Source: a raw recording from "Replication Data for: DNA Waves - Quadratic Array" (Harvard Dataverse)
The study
Cell-free polymer biophysics, with no cells or enzymes. Solutions of purified, stained DNA are driven by pressure through a microfluidic channel holding a square array of fixed micropillars. DNA length (1 to about 166 kbp), concentration, buffer and pressure vary between recordings.

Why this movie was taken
It is one of several pressures (10 to 1500 mbar among those listed) for 5 kbp DNA at 422 ng/uL in 5x TE with beta-mercaptoethanol (inferred 3%). Nominal pressure here is 20 mbar; when it was switched on or off is unknown. Widefield fluorescence, 10x, one panel, mid-array (inferred). Grey is DNA-bound dye (YOYO-1 per the paper); brightness roughly follows local DNA amount and illumination. Pillars (dark lattice, pitch about 18 µm) and walls are dark. About 1.60 µm/pixel (inferred). 225 frames, 42.1 ms apart, 25.26 to 34.69 s of a 60 s recording; exposure 19 ms; pairs of raw frames averaged; fixed contrast, gamma 0.8, so brightness cannot be compared between movies. Single molecules are not resolved, flow direction is not recorded, and fluid can pass several pillars between frames. It was not chosen for what it shows and may be uneventful.

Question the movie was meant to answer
How, if at all, does DNA fluorescence between the pillars vary in space and time at this pressure?

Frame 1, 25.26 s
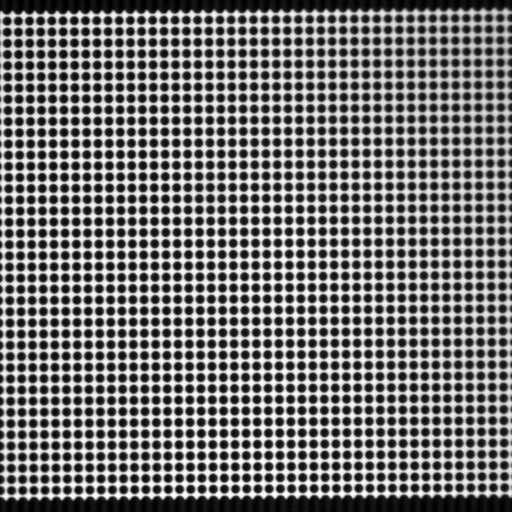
The system is a crowded solution of 5 kbp double-stranded DNA, each molecule a coil a few tenths of a micrometre across, with a contour length near 1.7 µm before the dye lengthens it slightly. By my estimate, 422 ng/uL is close to the concentration at which such coils begin to overlap, perhaps one to two and a half times it, so neighbours touch but should hardly entangle. The buffer's salt, probably some tens of millimolar, screens their charge to within a nanometre or two. Pressure pushes the solution between two side walls, where pillars repeatedly shear and stretch the coils. If stretching outpaces relaxation, which I guess takes milliseconds to a few tens of milliseconds here, elastic stress can build up. In related work with longer DNA and faster flow, such stress produces uneven DNA concentration and travelling waves [PMC10893274]. This recording tests whether short DNA at only 20 mbar does anything similar.

At this moment the DNA appears almost evenly distributed: stain fills the gaps and crossings from wall to wall, with no bands, streaks or depleted zones around pillars. A smooth dimming toward one end, reaching about 17% in the corner beside one wall, accompanies slightly softer pillar edges. Recordings of the same DNA from 10 to 1500 mbar show nearly the same dimming, so illumination or the device explains it better than DNA depletion. One frame cannot show whether the solution is flowing.

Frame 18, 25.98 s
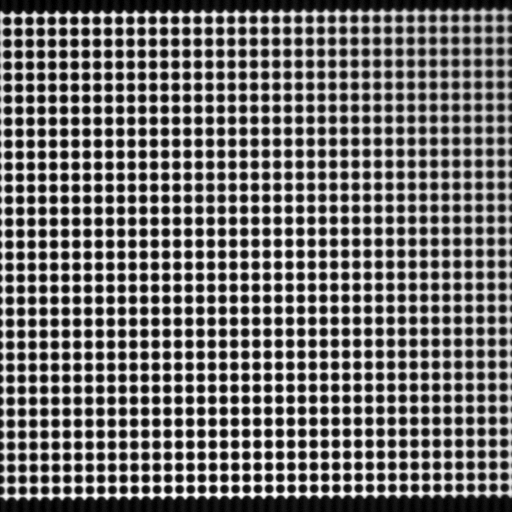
The DNA solution is flowing slowly past the pillars while staying almost evenly mixed. Faint mottling of the stain, only about 0.1% in contrast, is carried along the channel from the dimmer end toward the brighter one at about 0.1 mm/s. A coil therefore passes a pillar roughly every 0.2 s, or four pillars in this 0.7 s. By my relaxation guess that leaves it many relaxation times between pillars, so stress from one should fade before the next.

No broad band, patch or depleted wake forms; on a scale of several pillars the stain varies by less than 0.2%. Diffusion is unlikely to be hiding such structure. A 5 kbp coil probably diffuses only a micrometre or two in this time, and even a pattern repeating at every pillar would take seconds to fade. The dimmer end holds its place and shape while the mottling drifts past, so it is not a patch of DNA being carried by the flow. Because it lies upstream, it is also not bleaching that builds up along the path.

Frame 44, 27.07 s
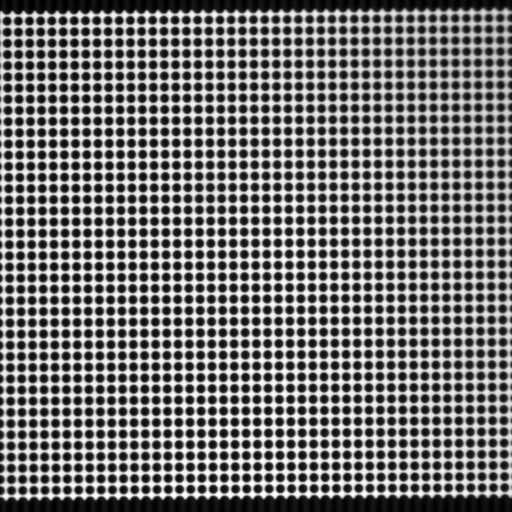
The DNA solution keeps flowing at about 0.1 mm/s over this further 1.1 s, seen again only in its faint carried mottling. The coils otherwise stay evenly spread through the gaps and along both walls, and no band or depleted lane appears, even briefly. A broad travelling wave should show as a bright or dark band in any frame that catches it. None exceeds about 0.2% of the local stain, so large waves are absent here, though finer structure hidden by blur at the pillar edges could escape notice.

Stain brightness also hardly declines. The fluid needs some 8 s to cross the view at this speed, so most molecules present now were already under the light a second ago. The steadiness therefore mostly reflects slow bleaching, with only partial replacement by fresh DNA. The simplest reading is that these short chains relax between pillars before their elastic stress can redistribute DNA on a visible scale.

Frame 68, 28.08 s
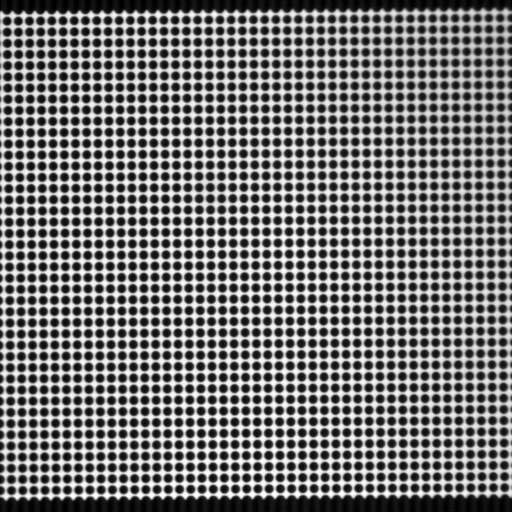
The DNA solution keeps moving gently past the pillars without becoming uneven: over this second the coils fill the gaps evenly, and no band, streak or depleted wake forms even where the field is dimmer. A broad wave could have slipped through unseen only by crossing the roughly 0.8 mm of array in view within about 0.2 s, at some 4 mm/s, which is implausible when the solution itself drifts at about 0.1 mm/s.

The comparison with long DNA is instructive. Phage λ DNA, about ten times longer, is roughly four times above its overlap concentration in a similar solution, and its relaxation time is given as 1.43 s [PMC10893274]. In an array of triangular pillars it formed waves only above about 3 mm/s [PMC10603618]. These 5 kbp coils probably overlap only slightly and relax within milliseconds to a few tens of milliseconds, while the flow is some thirty times slower. Stress from one pillar should therefore fade long before the next can add to it, which would explain the uniformity.

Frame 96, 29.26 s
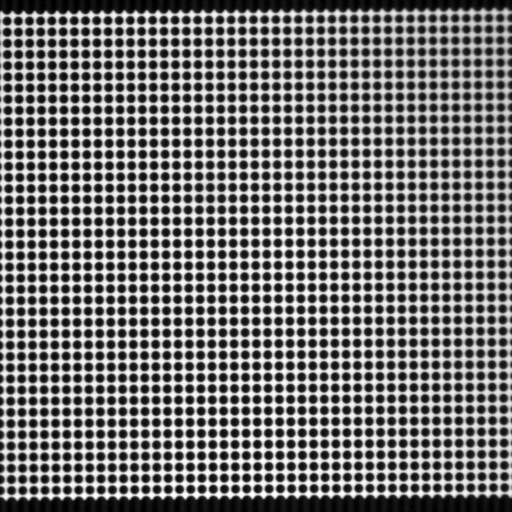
The flowing DNA leaves no resolved wake behind the pillars over this 1.2 s. The solution drifts along the channel at about 0.1 mm/s, yet the gaps just upstream and downstream of an average pillar match to within about 0.3%. Gaps between successive pillars along the flow are some 5% dimmer than those beside the pillars, but this difference reverses in faster-driven recordings, so it probably comes from focus or pillar geometry rather than DNA-poor stagnant zones. In related work with λ DNA, stable DNA-depleted dead zones were the first sign of elastic effects as flow rose [PMC10603618].

The larger unevenness, the dimmer end, stays fixed relative to the pillars instead of travelling, so it probably belongs to the optics or the device. What matters for the DNA is how coil relaxation compares with the time between pillars. At this speed that time is about 0.2 s, against my guess of milliseconds to a few tens of milliseconds for the coils. They should keep little memory of each pillar, which fits the uniformity.

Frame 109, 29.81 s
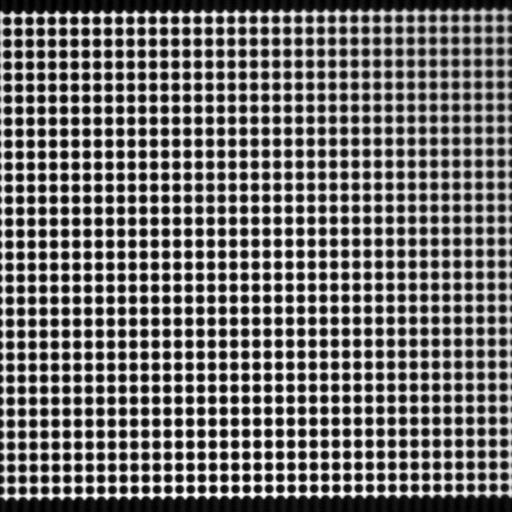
The DNA solution continues its slow flow over this half second without gathering: the coils fill the gaps evenly, no patch, band or wake appears even briefly, and the dimmer end stays fixed to the pillars.

The flow is slow enough for this absence to count at the scale of single pillars too. Each frame averages about 40 ms, during which the solution moves some 4 µm, about a fifth of the pillar spacing, so a patch one spacing wide would not be smeared away. The only carried structure is the faint mottling, about 0.1% in contrast. That is no more than I would expect from chance differences in molecule number, some tens of thousands of coils in each pillar-sized cell, or from slightly imperfect mixing. Most likely the coils relax before stress from successive pillars can gather DNA.

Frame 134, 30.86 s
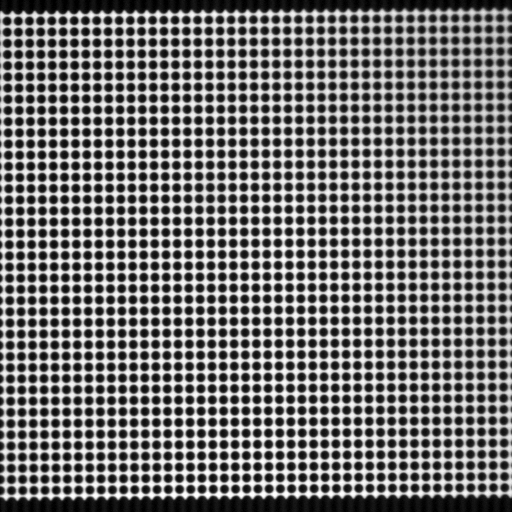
The DNA solution flows on at about 0.1 mm/s over this second, and its coils stay evenly spread through the gaps and up to both walls. No band, patch or wake outlasts the flicker between frames, and the dimmer end keeps its place relative to the pillars.

Diffusion is too slow to be erasing a stronger pattern unseen. With a guessed 2 to 3 µm²/s for these coils, a pattern repeating at every pillar would fade in roughly 3 to 4 s, and broader ones would last much longer. Both times are many frames and many pillar passages, so such a pattern would be seen if it formed with enough contrast. The even stain over 5.6 s therefore suggests that the flow gathers little DNA in the first place, because the coils relax quickly compared with the 0.2 s or so between pillars.

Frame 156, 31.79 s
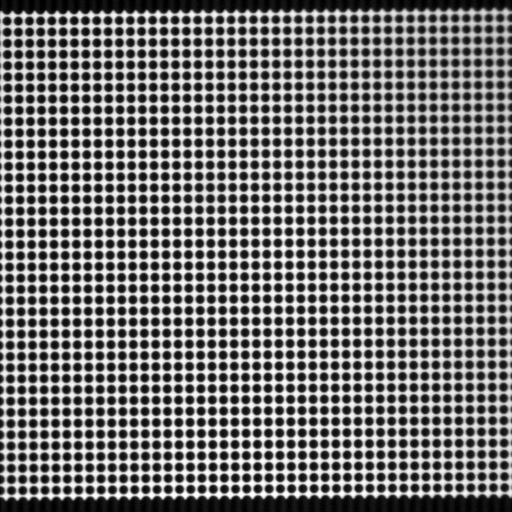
The flowing DNA shows no new structure over this 0.9 s: the coils stay evenly spread between the pillars and along both walls, and no band, patch or wake forms, even in the interval's most variable region.

This evenness describes how much DNA is present, not the shape of its molecules. Bound dye reports roughly the local amount of DNA, so a coil drawn out past a pillar would look much like a relaxed one. Even fully extended, a 5 kbp molecule is only about 1.7 µm long, roughly one inferred pixel. The slow flow, about 0.1 mm/s on average but faster in the narrow gaps, could still stretch coils briefly without showing here. In related work, polarised imaging of λ DNA found little orientation at low flow speed [PMC10893274]. What the frames argue against is the further step, in which stress from many stretched coils gathers DNA into visible rich and poor regions. With about 17 stiff segments per chain, each coil probably stores little stress and recoils quickly.

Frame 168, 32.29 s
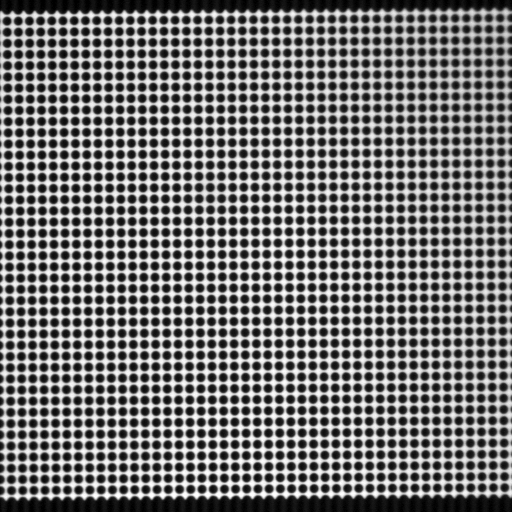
The DNA solution keeps drifting past the pillars over this half second without change: the coils fill the gaps evenly from wall to wall, and no broad band, patch or wake forms. The dimmer end again stays fixed relative to the pillars.

The pillars also show no sign of collecting DNA, although by now the flow has carried coils past some forty of them. No bright rim or tail has grown on any pillar, and no gap has filled with aggregate, over about 7 s. The salt that screens the coils could also weaken their repulsion from the walls or from each other, so sticking or clumping was possible. Its absence suggests that the molecules remain dissolved and free, although a thin adsorbed layer would be lost in the blur at the pillar edges. The uniform stain still fits short coils that relax before stress can gather them.

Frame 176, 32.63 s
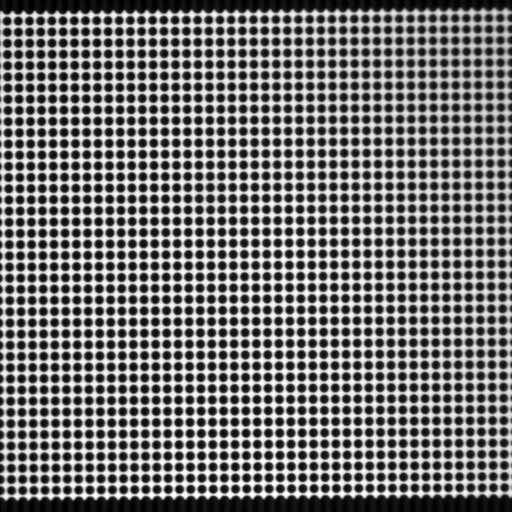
The flow carries the DNA only about two pillar spacings along the channel over this third of a second, and the coils stay evenly spread between the pillars and up to both walls. The dimmer end keeps its place.

The closely spaced views tighten the case against brief waves. A broad band of gathered DNA could have escaped here only by crossing the 0.8 mm of array in under about 0.1 s, near 8 mm/s, some eighty times faster than the solution itself is moving. A band that built up and dispersed in place would also need to vanish within that time, far faster than diffusion could erase it. The coils are therefore not gathering into broad bands even briefly, down to about 0.2% of the stain, though fainter unevenness or structure lost in the blur at the pillar edges could still be missed.

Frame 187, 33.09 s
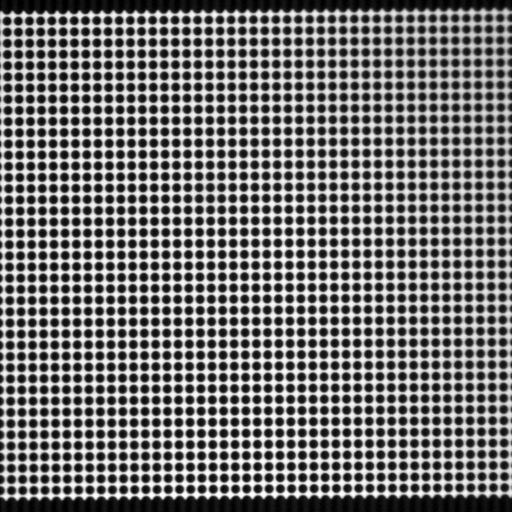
The DNA solution flows steadily through this half second. The coils still fill the gaps evenly up to both walls, with no band, patch or wake, and the dimmer end keeps its place relative to the pillars.

Osmotic pressure may help keep them even. To gather DNA, elastic stress must push chains together against their tendency to spread out. At this concentration I estimate about 8 × 10¹⁹ molecules per cubic metre, giving an osmotic pressure of at least roughly 0.3 Pa, and more where coils overlap and repel. Chains stretched only slightly would carry less elastic stress than that, so flow would have to deform them faster than they relax before gathering became likely. At about 0.1 mm/s, or five pillars a second, the flow probably falls short of this. The uniform stain suggests that the threshold is not being passed strongly enough to show, though the movie does not measure stress.

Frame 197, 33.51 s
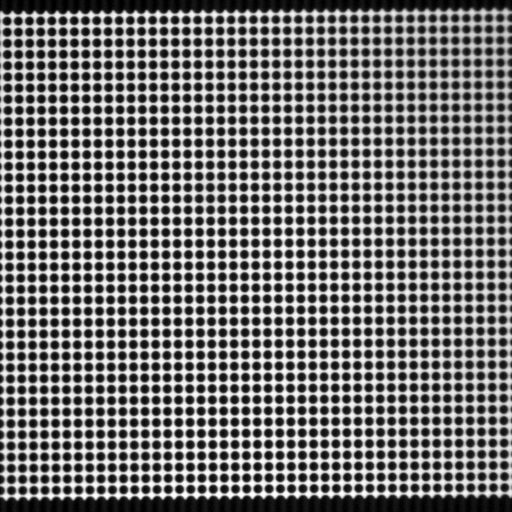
The flowing DNA remains even over this 0.4 s: the coils stay evenly spread in the gaps and along both walls, no band, patch or wake forms, and the dimmer end stays fixed to the pillars.

Chain length probably matters most for this quiet behaviour, together with the slow flow of about 0.1 mm/s. In dilute DNA, relaxation time is known to grow roughly as length to the power 1.5 to 1.8, so a 166 kbp molecule should take some 200 to 500 times longer to recoil than these 5 kbp ones, and longer still where chains entangle. At the same speed, with about 0.2 s between pillars, long molecules could therefore carry stretch from one pillar to the next while short ones lose it. The uniform stain fits that explanation but cannot prove it, because this recording contains only one chain length.

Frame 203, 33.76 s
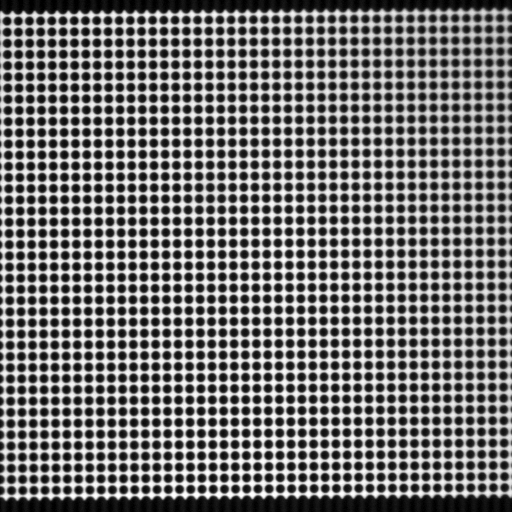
The DNA solution moves on by little more than one pillar spacing in this quarter second and does not otherwise change: the coils stay evenly spread between the pillars and up to both walls, no broad band, patch or wake forms, and the dimmer end keeps its place.

The stain itself alters the molecules a little. YOYO-1 slides between base pairs and lengthens DNA by about 0.5 nm per dye, up to roughly a third at full loading [PMC3799460]. Related pillar-array work used one dye per 50 base pairs [PMC10893274]. If the loading is similar here, the chains would be only about 3% longer than bare DNA and would relax hardly more slowly; at saturation they might exceed 2 µm. Either is a small shift compared with the hundredfold differences expected for the longest DNA in the study, so quick relaxation still plausibly explains the uniformity.

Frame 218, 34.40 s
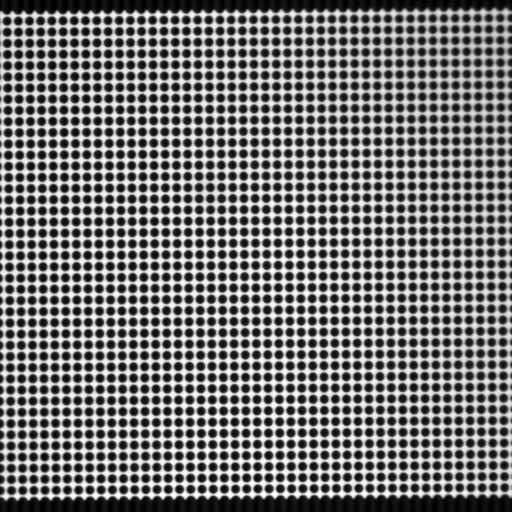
The DNA solution is still flowing at about 0.1 mm/s over this 0.6 s, and nothing gathers. The coils fill the gaps evenly up to both walls, no broad band, patch or wake forms, and the dimmer end keeps its place relative to the pillars. Across about 9 s, the answer at this pressure is therefore faint carried mottling of about 0.1%, no wave, and a fixed gradient that is probably optical. Short chains that relax before elastic stress can gather them are the likely explanation, since the flow gives them about 0.2 s between pillars.

The stain has dimmed by only about 0.3% in that time. Beta-mercaptoethanol, a known antioxidant, may help by slowing the light-driven damage that bleaches YOYO-1 and breaks DNA. Fresh solution also enters as the flow replaces the view about once in 9 s. Any breaks that did occur could shorten the chains without changing this even brightness.

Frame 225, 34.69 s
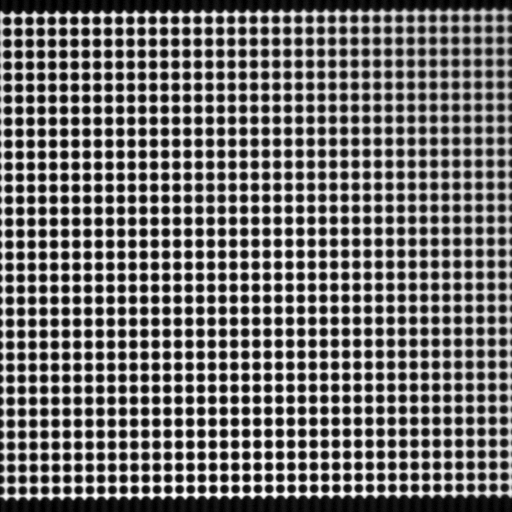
The DNA solution ends as it began, drifting slowly past the pillars without gathering. Over this last 0.3 s the coils fill the gaps evenly up to both walls, no broad band, patch or wake forms, and the dimmer end keeps its place relative to the pillars.

Over 9.4 s the only changes are the carried mottling, about 0.1% in contrast, and a fading of about 0.3%; the only clear variation in space is the fixed gradient, probably optical. Short, barely overlapping coils that relax between pillars remain the likely reason. Other pressures bear on this. At 10 mbar the mottling moves about half as fast with similar contrast, so the flow carries it rather than creating it. Excerpts at 200 and 300 mbar also show no broad band above about 0.3%, so the same short DNA seems to stay below the threshold when driven ten times harder. Longer DNA becoming uneven at lower speed would support the relaxation account further.

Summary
The system is a solution of 5 kbp DNA coils, stained and barely overlapping by my estimate, flowing between fixed pillars with no cells or enzymes. Fluid squeezing past pillars shears and stretches the coils. In related work with longer DNA and faster flow, coils that cannot relax between pillars build up elastic stress, which gathers DNA into uneven regions and waves.

None of that appears here, although the solution is moving. Mottling of about 0.1% in the stain, too faint to see by eye, is carried along the channel from the dimmer end toward the brighter one at about 0.1 mm/s, throughout the recording. Each coil therefore passes a pillar about every 0.2 s. At 25.26 s the DNA fills the gaps evenly from wall to wall, and it looks the same at 29.26, 31.79, 33.51 and 34.69 s. Short coils probably recoil within milliseconds to a few tens of milliseconds, too fast to carry stress from pillar to pillar at this speed. λ DNA, with a relaxation time of 1.43 s, formed waves in a related array only above about 3 mm/s [PMC10603618].

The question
At nominal 20 mbar, DNA fluorescence between the pillars varies in time only by faint mottling drifting with the flow and a fading of about 0.3% over 9.4 s. In space it shows a fixed dimming toward one end, about 17% in the corner. That dimming is nearly the same from 10 to 1500 mbar, so it is probably optical. Broad bands above about 0.2% are absent, and the gaps just upstream and downstream of the pillars match, so no wake is resolved.

The movie answers the question well for waves, patches and wakes. It cannot exclude structure hidden in the blur at pillar edges, stretching that leaves the amount of DNA unchanged, or events outside this window. It shows the flow but does not measure coil relaxation, so the reason for the evenness remains an inference.

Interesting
The mottling acts as a built-in flow tracer. At 10 mbar it moves at about half the speed with similar contrast, so the flow carries it rather than creating it. It may be chance differences in molecule number or slightly imperfect mixing; I am sure of the motion but not of the source. Its speeds spread widely around 0.1 mm/s, probably because fluid near the floor, roof and pillars moves slower. Adding dilute tracer beads would test the speed, and diluting the DNA would test the source.

The stain fades very little. Fluid takes about 8 s to cross the view, so replacement can explain only part of this; the dye probably also bleaches slowly, perhaps helped by beta-mercaptoethanol. Comparing the fading with the pressure off, with and without beta-mercaptoethanol, would separate the causes.

No bright rims, tails or clumps grow on the pillars, which suggests that the DNA stays dissolved and adsorbs little. My confidence is moderate, since a thin layer would be lost in the edge blur. Rinsing with dye-free buffer and imaging the remaining stain at higher magnification would test it.

